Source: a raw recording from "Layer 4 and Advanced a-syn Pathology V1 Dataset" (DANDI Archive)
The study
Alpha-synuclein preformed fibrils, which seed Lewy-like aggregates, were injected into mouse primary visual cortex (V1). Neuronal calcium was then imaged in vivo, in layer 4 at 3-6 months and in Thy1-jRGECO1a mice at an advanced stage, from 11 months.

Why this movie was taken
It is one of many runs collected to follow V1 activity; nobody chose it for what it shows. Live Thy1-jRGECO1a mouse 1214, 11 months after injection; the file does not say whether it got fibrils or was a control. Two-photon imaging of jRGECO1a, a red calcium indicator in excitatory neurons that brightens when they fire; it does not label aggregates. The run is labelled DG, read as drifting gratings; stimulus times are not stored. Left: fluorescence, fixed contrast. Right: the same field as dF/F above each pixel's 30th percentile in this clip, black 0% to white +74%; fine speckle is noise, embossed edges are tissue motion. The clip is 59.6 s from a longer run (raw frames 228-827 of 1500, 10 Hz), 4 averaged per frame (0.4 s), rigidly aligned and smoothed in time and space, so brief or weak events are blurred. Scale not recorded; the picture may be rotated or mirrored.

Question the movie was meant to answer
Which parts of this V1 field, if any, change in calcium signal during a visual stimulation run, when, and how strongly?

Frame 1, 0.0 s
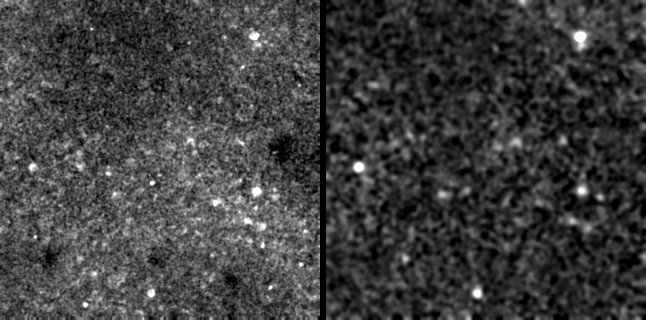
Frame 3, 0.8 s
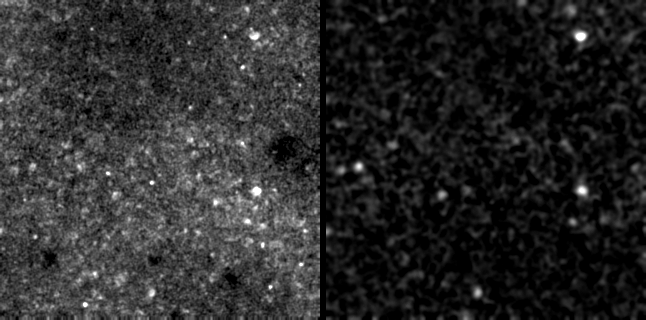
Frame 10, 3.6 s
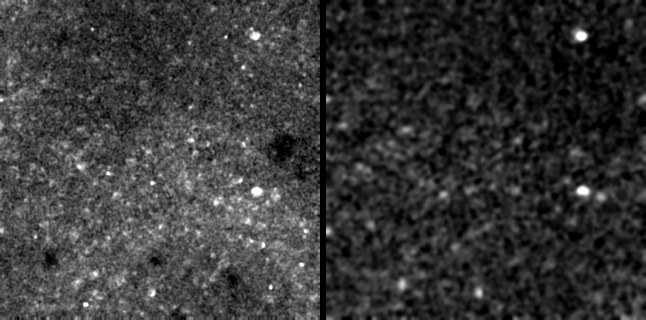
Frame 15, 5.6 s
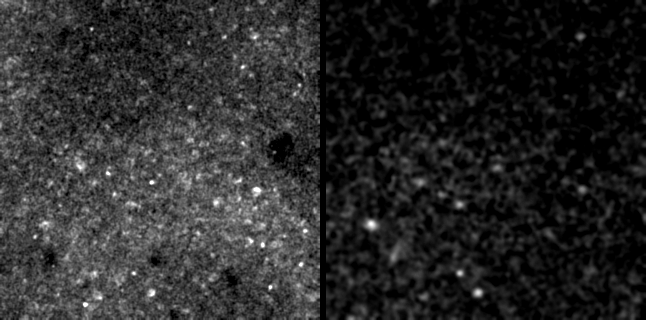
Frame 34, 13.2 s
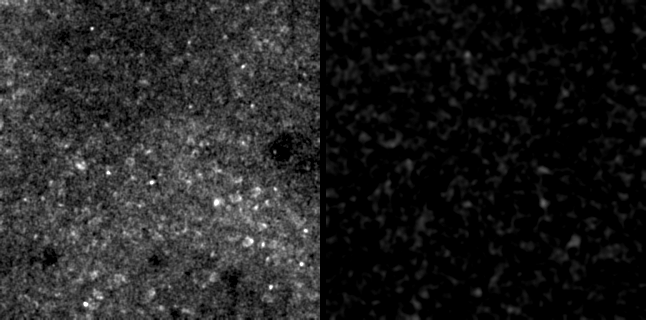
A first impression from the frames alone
A roughly 48 s replay of the opening ensemble, which also includes the lull and the pair that follow it. Seen: cells active at 0-5.6 s return at 48.4-54 s in nearly the same order. The match seems to run further than the opening group. The near-silence at 6.8 s has a counterpart near 55.2 s, and the two right-of-centre cells active together at 8.0-8.4 s fire together again at 56.0 s. The single right-of-centre cell, weak at 10.0 s, is strong at 57.6 s. Inference: twelve 4 s periods make 48 s, so a looped grating sequence is the simplest cause. If the stimulus does not loop, this would be a spontaneous replay of an ordered sequence lasting about 10 s, which would be much more unusual.

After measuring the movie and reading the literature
Cortical activity repeats after 48 seconds during gratings
In one visual stimulation clip from one mouse, population activity of the first 11 seconds partly returns about 48 seconds later, carried by a minority of cells, most simply because part of the stimulus order came round again, although the tissue was also in a similar imaging or arousal state both times.

What cannot be tested comes first: stimulus times are not stored and the clip holds two passes only, so the cause is inferred. A test the reader set, matching for imaging depth, was run by proxy and gave a mixed answer.

Seen: the first 11 s of activity in this V1 field partly returns. Similarity on 250 spots has one clear peak at 48.4 s, kept after removing slow states and reached in 0 of 500 chunk permutations. Among 79 cells with clear events, 25 beat their own 95% rolled level; 11 of 17 active in both passes peak within 1.6 s of the common delay, but only 5 within 0.8 s, and at the strictest threshold the cell count is no longer in excess. It is a tendency of a minority, one repeat in one clip. It continues into 6.8-11.2 s, on some twenty cells.

Three details do not stand. The lull is an ordinary trough of a ~4 s whole-field cycle. The single right-of-centre cell fires often. Order across ten strong cells is not significantly preserved.

During 0-5.6 s and 48-54 s the whole image also shares a pattern where no active cell lies, and 44 of 45 spots chosen for dimming in the first pass dim again. Depth change can do this, as described in running mice, and so can arousal. Removing inactive-pixel components leaves a 48 s peak in fast activity with up to five removed (p 0.04), but the unfiltered match fails once two are removed. That long plateau should not be read as firing alone. Smoothing and averaging act over about a second and cannot produce a 48 s peak; the excerpt limits the overlap to 29 frames.

The simplest cause is that part of the grating order recurred, about 60%. A ~4 s cycle is present in 4 of 4 grating runs, though weakly in 1 of 2 spontaneous runs too. The delay is 12 cycles; mouse 1215 repeats at 10. Neither of 2 spontaneous clips repeats. Against it, none of 5 other movies repeats significantly at 48 s, including the same mouse's other grating run, so a fixed loop is not shown.

Tuned V1 cells answering repeated gratings is established in this line, the nearest paper opened. What is left is a property of this recording. No source paper was found. Nothing here concerns fibrils: treatment is unknown and one mouse carries the claim.

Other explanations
Shared slow state (depth, or arousal with real modulation of cells) as the whole story, about 25%. For: masked-pixel match, shared dimming in 44 of 45 spots, and the un-filtered peak failing once 2 or more state components are removed. Against: a narrow peak at 48.0-48.4 s after slow removal with up to 5 components out (p 0.04 or less), a match at 6.8-11.2 s outside the block, and dark structure barely matching (0.008 vs -0.016).
Chance or selection, about 9%. For: one repeat, few independent windows, not in the same mouse's other DG run, no excess of single cells at the strictest threshold. Against: 0 of 500 chunk permutations, 25 of 79 cells above their own 95% level.
Internally generated ordered replay, about 5%. For: no 48 s repeat in the other DG run. Against: order test not significant, no repeat in 0 of 2 spontaneous clips.
Duplicated or spliced frames, about 1%: against, the two passes differ cell by cell (left-edge and low cells) and correlate at only 0.15-0.23.

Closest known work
Nearest opened: PMC6181368 (passages). Same: Thy1-jRGECO1a, V1, drifting gratings, tuned cells answering repeats of the same direction (8 directions, 5 trials). Differs: anaesthetised, healthy, stimulus times known. Left as new: only that one stretch of this unlabelled run recurs at ~48 s, a property of this recording rather than a biological result.
PMC7318612 (passages). Same: in awake V1, axial shifts brighten some ROIs and dim others during running. Differs: small synapses, vessel dye, z measured.
PMC8643497 (passages): fibril-seeded S1, higher activity and whisking-linked correlation; nothing about repeats at stimulus-cycle lags.
PMC8376248 (not opened, abstract): V1 ensembles recurring over weeks; different time scale.

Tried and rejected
Residual lateral shift: under 0.5 px per frame. Dark structure as a pure depth control: near zero here, not decisive. First map of dimming spots used both windows to choose spots; redone choosing on one. Processing as a cause: 1-2-1 temporal smoothing spans 3 frames (about 1.2 s), 4-frame averaging 0.4 s and the dF/F baseline is one constant per pixel (and was not used), so none can make a 48 s peak. Excerpting matters: the clip allows only 29 frames of overlap at this lag. Rigid alignment cannot remove depth change, which can make part of the block. Corrected from the first version: it said the 4 s cycle was in three of four DG runs and neither spontaneous run; tested, it is in 4 of 4 DG runs, and 1 of 2 spontaneous runs also passes weakly.

